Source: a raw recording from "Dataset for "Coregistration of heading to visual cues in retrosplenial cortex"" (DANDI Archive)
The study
Awake mice are head-fixed under a two-photon microscope in a round, air-floated chamber with visual cues on its wall. Heading relative to the wall changes while calcium activity is imaged in posterior dysgranular retrosplenial cortex, to study how the sense of heading is aligned with visual landmarks.

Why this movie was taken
It is one of many recordings, not chosen for what it shows. Female mouse SKKS089 (TITL-GCaMP6s, Slc17a7-Cre) has GCaMP6s in excitatory neurons; brightening reports calcium rises from firing. A motor turns wall and floor around the mouse, with the first of two cue sets swapped between recordings. This is the first rotation block, lit according to the protocol. Heading starts at 120 degrees and advances about 20 degrees per second; full turns end at 18.6, 36.6 and 54.4 s. Cue positions were not recorded. One greyscale panel, 1.36 µm per pixel (about 650 µm across). 150 frames, 0.4 s apart, 0 to 59.6 s, each averaging 4 raw frames; timing assumes 10 frames/s as in the paper (the file states about 20). Only the first 600 of 7550 raw frames, cropped centrally, smoothed, at fixed contrast. Sideways motion was corrected; focus shifts and bleaching were not. Brief events are blurred; the picture may be rotated or mirrored.

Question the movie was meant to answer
Does the activity of individual retrosplenial neurons vary with heading relative to the visual cues, and is any such pattern repeatable across turns?

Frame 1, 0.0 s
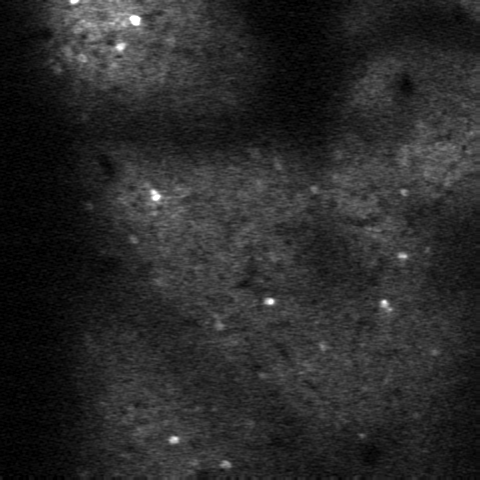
The excitatory neurons of dysgranular retrosplenial cortex carry GCaMP6s, so each soma brightens when firing lets calcium in through voltage-gated channels, and it fades over a second or more as calcium is cleared. From other work, this area combines visual input with head-direction signals from the anterior thalamus and postsubiculum, and some of its cells fire at preferred headings. Here the mouse's head is fixed while the wall turns, so the vestibular organs report no head rotation. Any heading-locked activity would therefore have to come mainly from the cues, or from the animal's own movements. The test is whether a cell brightens at the same heading on each turn.

At the start, at 120 degrees, the population looks sparse: about ten soma-sized spots stand out, including a touching pair, against the diffuse glow of neuropil, the mesh of dendrites and axons. In the brightest patch, a few faint rings fit resting cells whose nuclei exclude the indicator. The broad dark bands are probably shadows of overlying blood vessels, which would hide activity beneath them. One frame cannot tell a firing neuron from one with a high resting signal, such as an overfilled cell, so tuning cannot be judged yet.

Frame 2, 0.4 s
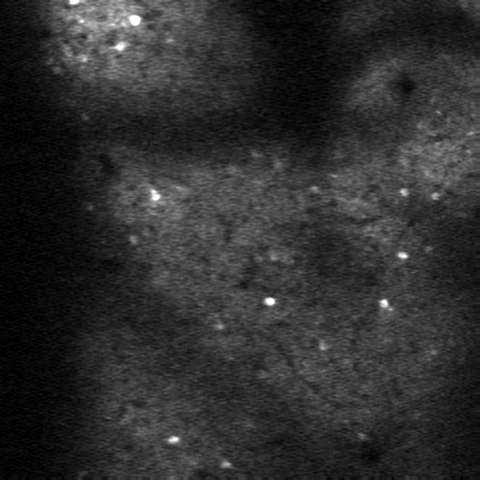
One excitatory neuron has probably just fired a short burst. At a heading of about 128 degrees, a soma with no visible signal at 0.0 s now stands out from the neuropil, and another about 40 µm away, already faintly visible, is somewhat brighter. Each action potential opens voltage-gated calcium channels, and in other cortical recordings GCaMP6s reports the resulting calcium within a few hundred milliseconds, so one 0.4 s step is long enough for such a rise. A small drift in focus could also bring a cell into view: the fine texture of the neuropil and its dark gaps changes nearby and in the brightest patch too. If the new spot fades over the next second or two while its neighbours hold, firing becomes the better reading.

The brightest somata, including the touching pair, hardly change. GCaMP6s decays too slowly for this to separate continuing activity from high resting signal. Heading has advanced only about 8 degrees, so one onset says nothing yet about tuning.

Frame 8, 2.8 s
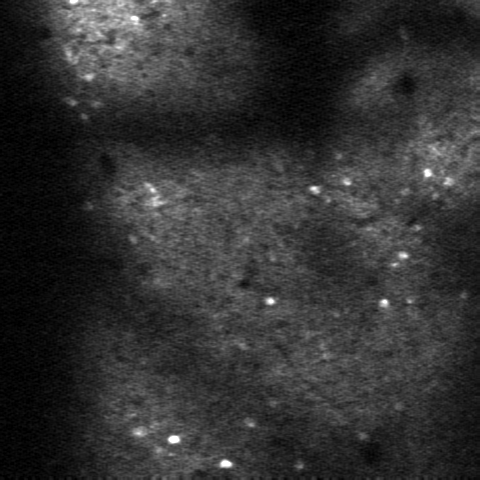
The active set of retrosplenial neurons is turning over as heading advances from about 127 to 171 degrees. Of the two neurons that brightened at 0.4 s, the one already faintly visible keeps rising until 1.2 s, to about twice its starting signal, and falls to about a third of that peak by 2.8 s. Its newly visible neighbour peaks at once, dims by about 0.8 to 1.2 s and then stays weakly bright. The slow decay, as calcium is cleared and GCaMP6s releases it, favours firing over a focus shift. The touching pair and two somata in the brightest patch also dim, so their earlier signal was at least partly activity rather than fixed overfilling.

Meanwhile other neurons brighten one after another: two about 45 µm apart by about 1.6 s (149 degrees), and a third, about 40 µm from the fading cell, from about 1.6 to 2.0 s, still rising at the end. Two more, far away, also become brighter. Staggered onsets, steady neighbours and unchanged vessel shadows make a focus shift unlikely as the main cause. Rising and fading cells lie intermixed, without a travelling wave.

Such succession would fit cells preferring different headings, but movement, arousal or spontaneous firing could produce it too. The next turn's pass through these headings is the test.

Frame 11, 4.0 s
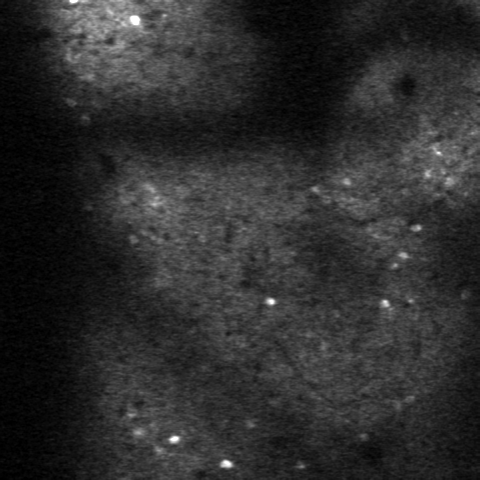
The succession continues as heading moves from about 171 to 195 degrees, with a few excitatory neurons rising while several others decay. A soma in the brightest patch, modest through 3.2 s, brightens at 3.6 s and again at 4.0 s. Two steps of growth suggest continued firing, each spike adding calcium before the last has cleared. Another, in the bright neuropil toward the far side, climbs over the same steps to about twice its starting signal. A weaker soma near the close pair to its side of the field centre brightens mainly in the last step, so its onset needs confirming.

Elsewhere calcium is being cleared: one soma fades steadily, and another, about 150 µm away, holds until 3.2 s before dropping to about half. Their different timing points to firing ending separately in each cell. The touching pair also dims further, but the neuropil's glow falls by about a tenth across the field at the same time, so the milder losses may partly reflect a shared change rather than each cell's own firing.

A few bright somata change little, which could mean sustained firing or high resting signal. Heading preference remains untested until these angles return, about 18 s later.

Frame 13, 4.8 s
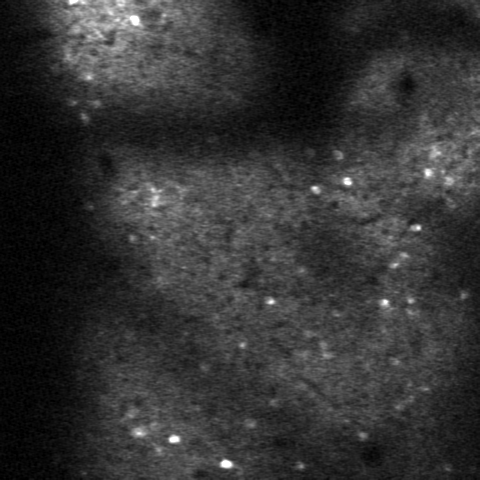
Several excitatory neurons probably fire together now, as heading moves from about 195 to 210 degrees, so activity no longer passes mainly from one cell to the next. Two somata about 45 µm apart and a third roughly 110 µm beyond them, all dimmed by 4.0 s, are brighter at 4.4 s and much brighter at 4.8 s. None is new: all three were bright at 2.8 s (171 degrees), so they are firing again within about two seconds. Growth over two steps suggests that repeated spikes are adding calcium faster than it is cleared.

Many weaker somata also emerge: about three quarters of the visible cells gain signal, and the neuropil, which pools the dendrites and axons of many neurons, brightens by about 14%. This is too widespread and synchronous for separate heading preferences to be the simplest reading; a shared input, such as arousal or the onset of movement, could recruit them. An overall brightness change could also lift every signal. But the typical cell gains about 40%, one bright soma near the field centre dims, and the fine dark vessel-like line is no sharper, so neither that nor refocusing explains it all. Persistence over the next second, and recurrence near 22 s, will be informative.

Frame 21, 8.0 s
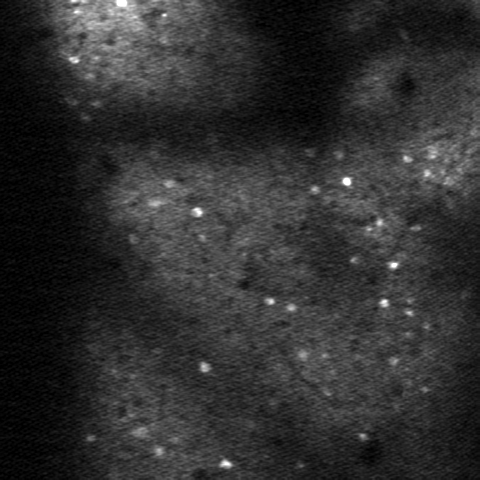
The retrosplenial population returns to staggered activity as heading moves from about 210 to 271 degrees. The three neurons that rose together by 4.8 s now part: one stays bright throughout, the second fluctuates and dims by 8.0 s, and the third fades after 6.4 s. A shared trigger may have recruited them, but their later firing probably differs, and one common focus shift would not readily explain it.

New activity comes in sequence. Two excitatory neurons about 210 µm apart strengthen between 6.0 and 6.4 s (234 to 241 degrees) and stay bright, probably through repeated firing. Another emerges beside a steadier cell by 6.8 s (249 degrees), and a weaker one appears at 7.2 to 7.6 s. Meanwhile, one of the two bright lower cells judged steady earlier fades progressively to about a fifth, so its signal was at least partly activity. Successive heading preferences could produce this turnover, as could changes in movement or arousal; the cells' behaviour near 24 to 26 s will test them.

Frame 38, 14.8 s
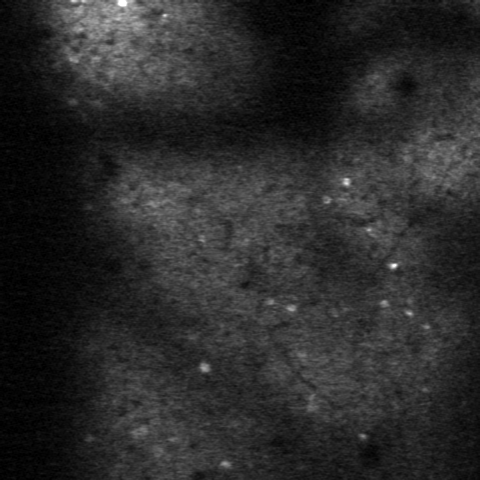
Firing probably passes between neighbouring excitatory neurons as heading runs from about 271 degrees through zero to about 46 degrees. In a pair about 30 µm apart, one soma is bright alone at 10.4 s, both are bright at 11.2 s, and the partner outlasts it at 13.6 s before fading. A similar handover occurs about 150 µm away: one neuron fades after 11.2 s, and another about 35 µm from it brightens at 13.6 s. These opposing changes within such short distances argue against a common focus shift. Overlapping heading preferences could produce them, as could local circuit dynamics or movement.

Several neurons dip together near 9.2 s and recover by 10.4 s, and the neuropil dips and recovers with them, so shared drive may also modulate firing. By 14.8 s the active set is sparse, about half the number of cells bright at 13.6 s. One soma stays bright throughout, so it fires persistently or has high resting signal. The late losses come with a 10% fall in neuropil glow across the field, while the fine dark vessel-like line stays equally sharp, so fading activity or overall brightness explains them better than defocus. The pair's sequence should recur near 28 to 32 s if heading sets it.

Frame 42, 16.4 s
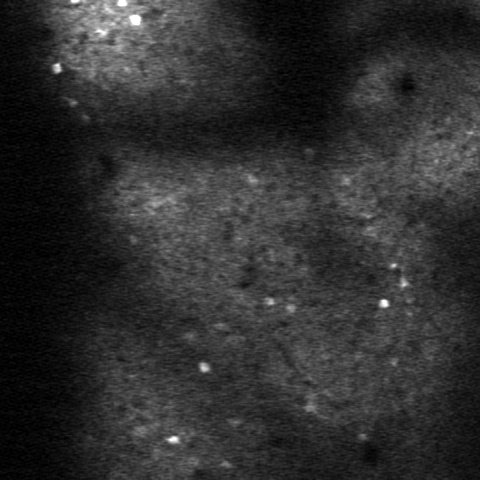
A new group of excitatory neurons starts firing as heading moves from about 50 to 80 degrees, refilling the active set that was sparse at 14.8 s. Two somata in and beside the brightest patch, about 125 µm apart, jump from almost nothing at 15.2 s to strong signal at 15.6 s and stay bright, probably because a burst loaded calcium faster than it could be cleared. Far across the field, a third neuron climbs from 15.2 to 16.0 s. A fourth, lower down, rises mainly from 16.0 s, and another appears about 25 µm from a fading cell by 16.4 s.

Meanwhile several formerly bright cells lose calcium, one of them about 50 µm from the climbing neuron. Such opposite changes among neighbours make defocus an unlikely main cause. The shared onset near 65 degrees could reflect similar heading preferences or a brief common drive, such as movement. Recurrence near 33 to 34 s would favour heading. The long-lasting soma remains steady, so it has shown no preference so far.

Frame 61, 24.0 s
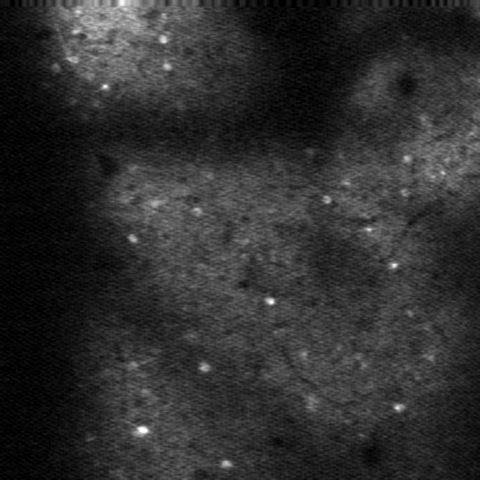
Retrosplenial activity has turned over as the second turn begins, with heading moving from about 80 to 228 degrees. One excitatory neuron, faint at 17.6 s (about 100 degrees), is intensely bright at 18.8 and 20.0 s with a thin process, probably a calcium-loaded dendrite. Such a large rise suggests a strong burst or repeated firing. It dims by 21.6 s and is nearly gone by 24.0 s, while a neuron only 20 µm away appears by 22.8 s.

The two cells that jumped at 15.6 s stay bright to 20.0 s, then fade. Between 20.0 and 21.6 s (148 to 180 degrees), several scattered neurons switch on or rebrighten together. Their fates then differ: one fades by 24.0 s, another keeps rising. Shared drive may have recruited them, or overlapping heading preferences.

These headings are now being revisited, but the broad emergence seen near 216 degrees has no clear counterpart at the sampled times. Only matching individual cells across turns can establish tuning. The long-lasting soma persists, slightly dimmer.

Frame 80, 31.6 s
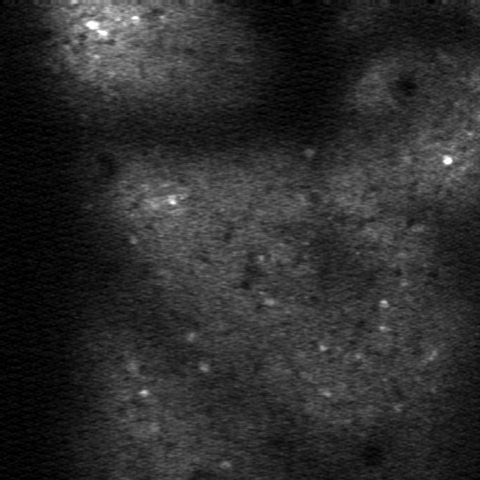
Firing passes through several overlapping groups of retrosplenial neurons as heading moves from about 233 degrees through zero to 23. One soma peaks near 25.2 s (257 degrees). By 26.4 s (280 degrees), three others have risen strongly: one beside the round vessel-like shadow and two farther away. All four then decay at different rates and are faint or gone by 31.6 s. A lower neuron is brightest at 28.0 s (312 degrees). One near the far-side edge emerges at 29.2 s and is intense from 30.4 s (0 degrees), while two adjacent cells in the brightest patch strengthen by 31.6 s.

A strong lower soma holds until 26.4 s and is almost gone by 29.2 s, while a neighbour about 50 µm away is bright at 30.4 s. Such opposing changes favour separate firing. However, a fine dark line blurs from about 31.2 s, so defocus may contribute to the latest losses.

Heading preferences would fit this succession, but the same cells do not repeat it. None of the four stood out at these headings on the first turn; two had fired near 140 and 86 degrees instead. The central pair whose handover was due near 28 to 32 s stays dim or silent, and the soma that strengthened near 240 degrees on the first turn is already fading here.

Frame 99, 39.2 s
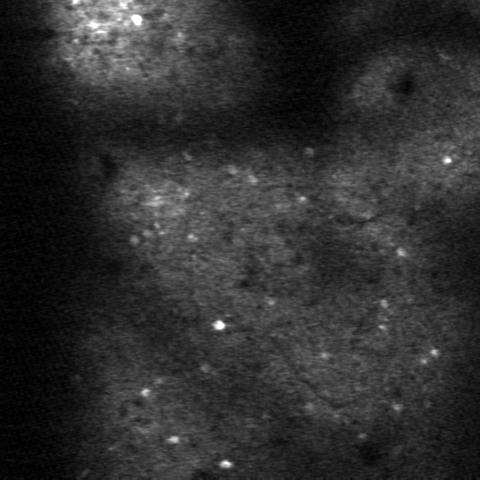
Firing moves between overlapping groups of excitatory neurons as the second turn ends and the third begins, with heading going from about 23 degrees through 120 to 174. Of two adjacent cells in the brightest patch, one fades to a faint ring by 32.8 s and the other dims only partly. A nearby soma in the patch and another at the lower edge of the field strengthen by 34.0 s (71 degrees), then stay bright, probably through repeated firing. Two somata about 35 µm apart peak around then and decay by 38.0 s.

Near 36.8 s (127 degrees), new cells join: one weakens again by 39.2 s, while another, about 125 µm away, holds through 38.0 s and becomes intense at 39.2 s, probably from an added burst. A fine dark line is blurred at 31.6 s and sharp by 34.0 s, so refocusing may contribute to the early gains, but these opposite trends favour separate firing.

The rise near 68 degrees partly repeats the group onset at 15.6 to 16.4 s. The patch soma that jumped then (62 degrees) brightens again at 33.6 to 34.0 s (63 to 71 degrees). But its partner at the patch edge stays silent, the far-off neuron is already bright by 32.0 s, and the lower one rises only after 36 s. Recurrence is therefore limited to part of the group.

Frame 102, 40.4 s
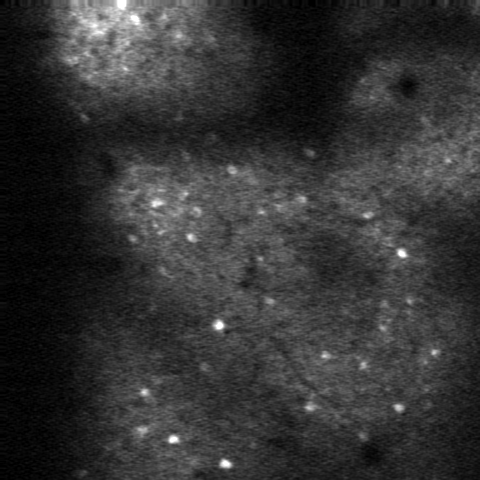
Excitatory neurons hand over firing rapidly, then many brighten at once, as heading moves from about 174 to 198 degrees. One soma toward the edge of the field holds until 39.6 s, then falls to less than half its signal by 40.4 s. Another flares at 39.6 and 40.0 s and drops back, which fits a short burst. A third, about 105 µm from the second, stays moderate until 40.0 s and becomes intense at 40.4 s, probably because new spikes added calcium before the earlier load had cleared.

In that last step several scattered somata also emerge or recover, including two lower cells that had dipped at 39.6 s, and the neuropil brightens by about 10%. Such synchrony suggests shared drive, perhaps movement, more than separate tuning. A fine dark vessel-like line, blurred at 39.6 s, sharpens and the padded edge widens, so tissue motion and refocusing probably explain part of it. Broad recruitments came at 148–180 and near 210 degrees on earlier turns, but the whole field also brightened near 10.4, 12.8 and 17 s, at unrelated headings, so this sector is not special.

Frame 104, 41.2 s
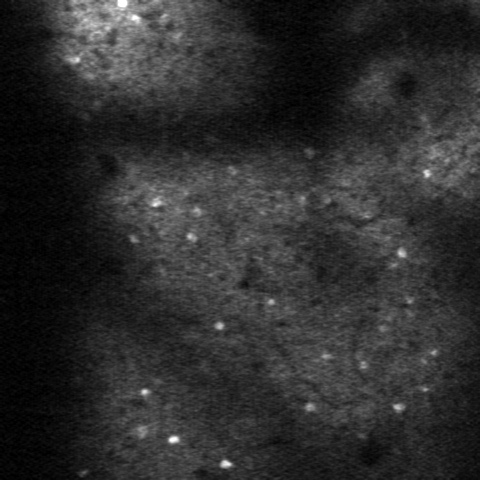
The broad recruitment of excitatory neurons does not last: as heading moves from about 198 to 215 degrees, many weaker somata sink back towards the neuropil, while a few cells begin to signal. Two of the brightest somata, about 265 µm apart, dim stepwise, as expected if firing stopped and calcium was being cleared. The neuropil's glow falls by about 13% with them and the typical cell loses about a fifth, yet the fine dark line stays sharp, so defocus does not explain the loss even though the padded edge shows the tissue moving back sideways. A fall in shared activity, or in overall brightness, probably adds to separate decays.

Against this fading, one neuron beside the bright neuropil toward the field's far side emerges by 40.8 s and strengthens by 41.2 s, and another at the edge of the brightest patch appears and holds. Both have fired before. The far-side cell is the one that rose from about 1.6 to 2.8 s and stayed bright through 210 degrees on the first turn, but it was silent here on the second. The patch-edge cell was active at about 190 to 225 degrees on the second turn, but nearer 270 on the first. The two brightest lower cells stay nearly steady. Matching both at about 58 to 59 s would test tuning.

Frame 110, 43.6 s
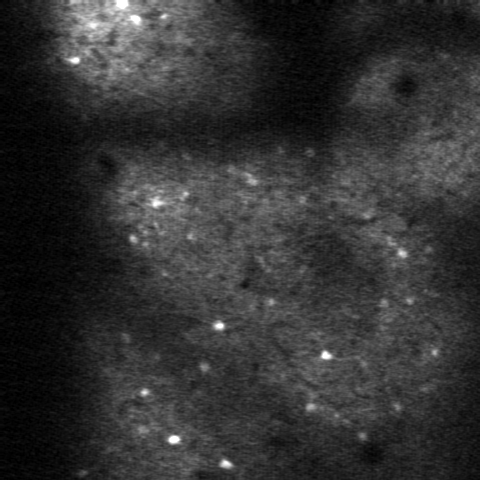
Retrosplenial activity shifts to a partly new set of excitatory neurons as heading moves from about 215 to 263 degrees. The clearest onset is a lower central soma that is nearly lost at 42.4 s, returns at 42.8 s and becomes intense by 43.6 s, probably because repeated spikes outpaced calcium clearance. A faint process beside it may be its calcium-filled dendrite. Two others emerge by 42.8 s and persist, and one in the brightest patch also strengthens.

Meanwhile, the far-side newcomer of 40.8 s fades over about a second and is gone by 43.6 s, which favours a brief firing episode near 200 degrees over refocusing alone. The patch-edge newcomer stays bright.

Several somata, including the two bright lower cells, dim together until about 43.2 s and recover at 43.6 s as the neuropil brightens by about 12%. Fine structure is no sharper, so shared drive or an overall brightness change exaggerates that last rise, rather than focus. Of the cells active now, the patch-edge soma was also bright near 263 degrees on the first turn. The lower central soma was only weakly visible at this heading then and silent on the second turn, so its burst does not look locked to heading.

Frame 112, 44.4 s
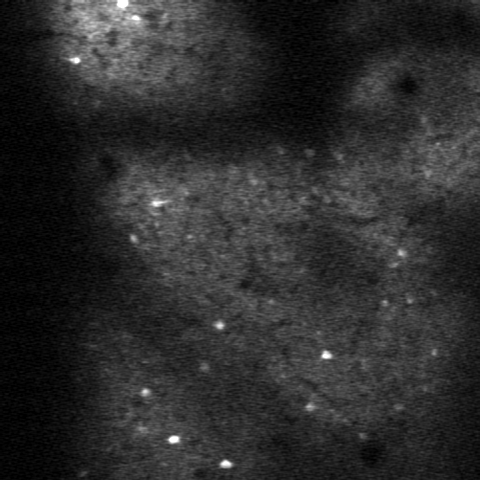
Excitatory neurons are sustaining activity in a few cells while signal falls in many others, as heading moves from about 263 to 279 degrees. Several weaker somata, including two in the brightest patch, fade over 44.0 and 44.4 s, and the round soma below the field centre dims stepwise. The neuropil glow falls by about 15% across the field while the fine dark line keeps its contrast, so a drop in shared activity or overall brightness, not defocus, probably adds to genuine calcium clearance.

The lower central soma that surged by 43.6 s stays intense, consistent with repeated spikes or slow GCaMP6s decay. Its faint process is already lost by 44.0 s: calcium may clear faster from a thin dendrite, or the process may have left the focal plane. The two bright lower cells also hold, although such bright somata saturate the display, which could hide a moderate fall. A small spot appears beside a dimming soma on the far side, too weak to call firing.

One turn earlier, a soma beside a round vessel-like shadow was strongly bright at 280 degrees, together with two others farther away; none of them rises comparably now, which weakens the case for reliable heading tuning in those cells.

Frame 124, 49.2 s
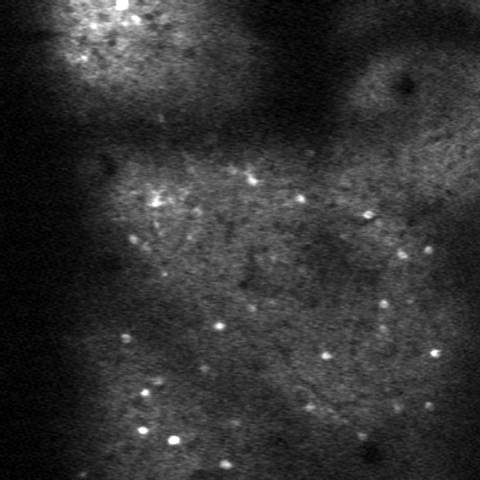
A fresh succession of excitatory neurons fires as heading moves from about 279 degrees through zero to 16. The soma below the field centre, fading at 44.4 s, brightens by 45.2 s, is intense at 46.0 and 46.8 s (311 to 328 degrees), then dims by 49.2 s, as if repeated spikes loaded calcium and then slowed. A far-side soma rises by 45.2 to 46.0 s and stays bright. By 46.8 s three more have joined, two along the upper part of the central tissue and one about 45 µm from a steadily bright lower cell; another upper soma follows by 47.6 s. Meanwhile a soma at the brightest patch's lower edge fades by 46.0 s, so focus cannot be the main cause.

Some weaker gains at 49.2 s come as the neuropil brightens by about 10% across the field and are less secure. The succession does not repeat the second turn's. The lower neuron that peaked near 312 degrees then and the far-side one intense near 0 are different cells from these. The two leaders now, below the field centre and on the far side, were silent at the same headings on both earlier turns. That is evidence against stable heading tuning in them.

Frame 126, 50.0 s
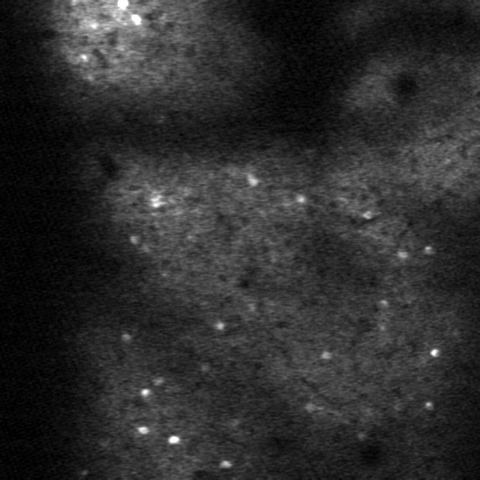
Many excitatory neurons lose signal together as heading moves from about 16 to 32 degrees, with only a few sustaining or gaining activity. The soma below the field centre, another about 150 µm from it and three along the upper part of the central tissue dim over both steps, as expected if firing slowed and calcium was being cleared. The neuropil weakens too, by about 13%, but the fine dark line stays sharp, so a fall in shared activity or overall brightness, rather than defocus, exaggerates these losses. That supports the caution about the weak gains at 49.2 s, several of which have already reversed.

Against this trend, a soma near the lower far-side edge, barely visible at 48.8 s, has appeared by 49.2 s and keeps brightening to 50.0 s, so it has probably begun to fire. One soma in the brightest patch also brightens clearly at 50.0 s, probably from a new burst. It is not one of the two adjacent patch cells active near 20 degrees one turn earlier, but the neuron that switched on near 60 degrees on the first two turns; it has been bright through much of this turn, so its activity no longer marks that heading. The intense far-side soma and the brightest lower cells largely persist.

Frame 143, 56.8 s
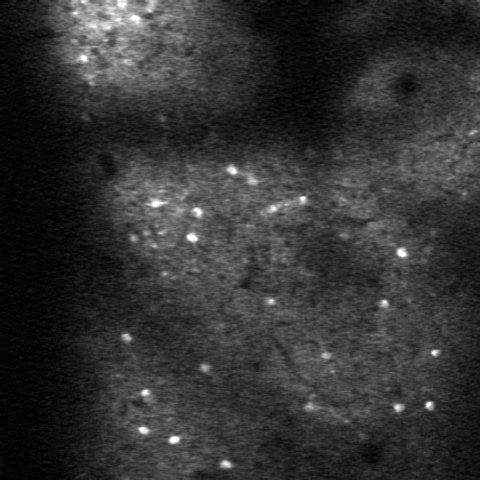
Excitatory neurons keep handing over firing as heading moves from about 32 degrees through 120 to 169, and then several brighten at once. In the brightest patch, a soma flares with thin, probably dendritic, processes near 51.2 s and has mostly dropped back by 52.4 s, which fits a short burst; it was also bright near 0 to 23 degrees one turn earlier. The lower far-side soma that appeared at 49.2 s is intense by 51.2 s and stays so, probably through sustained firing. In an upper pair about 30 µm apart, one neuron stays bright until 56.4 s and dims at 56.8 s, while its partner gains from 53.6 s and leads by 56.8 s. The soma below the field centre loses its calcium signal after 53.6 s and is nearly gone by 56.8 s.

Between 55.6 and 56.8 s a soma that had been invisible for seconds becomes intense, and others strengthen together as the neuropil brightens by about 20%. The dark vessel-like line, blurred at 56.4 s, also sharpens, so refocusing probably adds to this. Some recruits have a history here: the intense soma fired from about 120 to 200 degrees one turn earlier, and three others rose together by 21.6 s (182 degrees). But the mix of cells rising resembles those near 49.2 and 54 s, at about 16 and 117 degrees, as closely as the one at 40.4 s (198 degrees), so shared drive fits better than a preferred heading.

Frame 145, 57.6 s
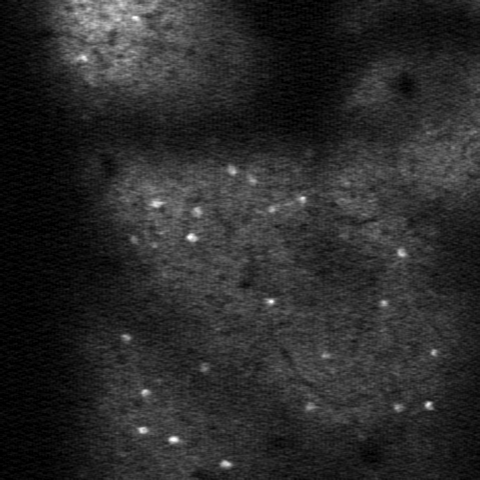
The broad recruitment at 56.8 s collapses almost at once: as heading moves from about 169 to 186 degrees, most excitatory neurons lose signal over both steps. The far-side soma that was intense fades, both members of the upper pair are dimmer, and the beaded process, probably a dendrite, beside another upper soma weakens. Ended bursts and calcium clearance would do this. The neuropil dims by about a fifth at the same time, but the typical cell loses about a third and the dark vessel-like line stays sharp. Defocus is therefore unlikely; a fall in shared drive, or in overall brightness, probably adds to each cell's own decay.

A soma near the field centre brightens against this trend, probably from continued firing, while one upper soma and the brightest lower cells remain strong. Their persistence shows that the loss is not uniform.

Similar brief rises and falls of the whole field came near 40.4, 43.6, 49.2 and 54 s, at headings from 16 to 263 degrees. The synchronous gain at 56.8 s is therefore one of a series that does not follow heading, and is weak evidence for recurrent heading-driven recruitment.

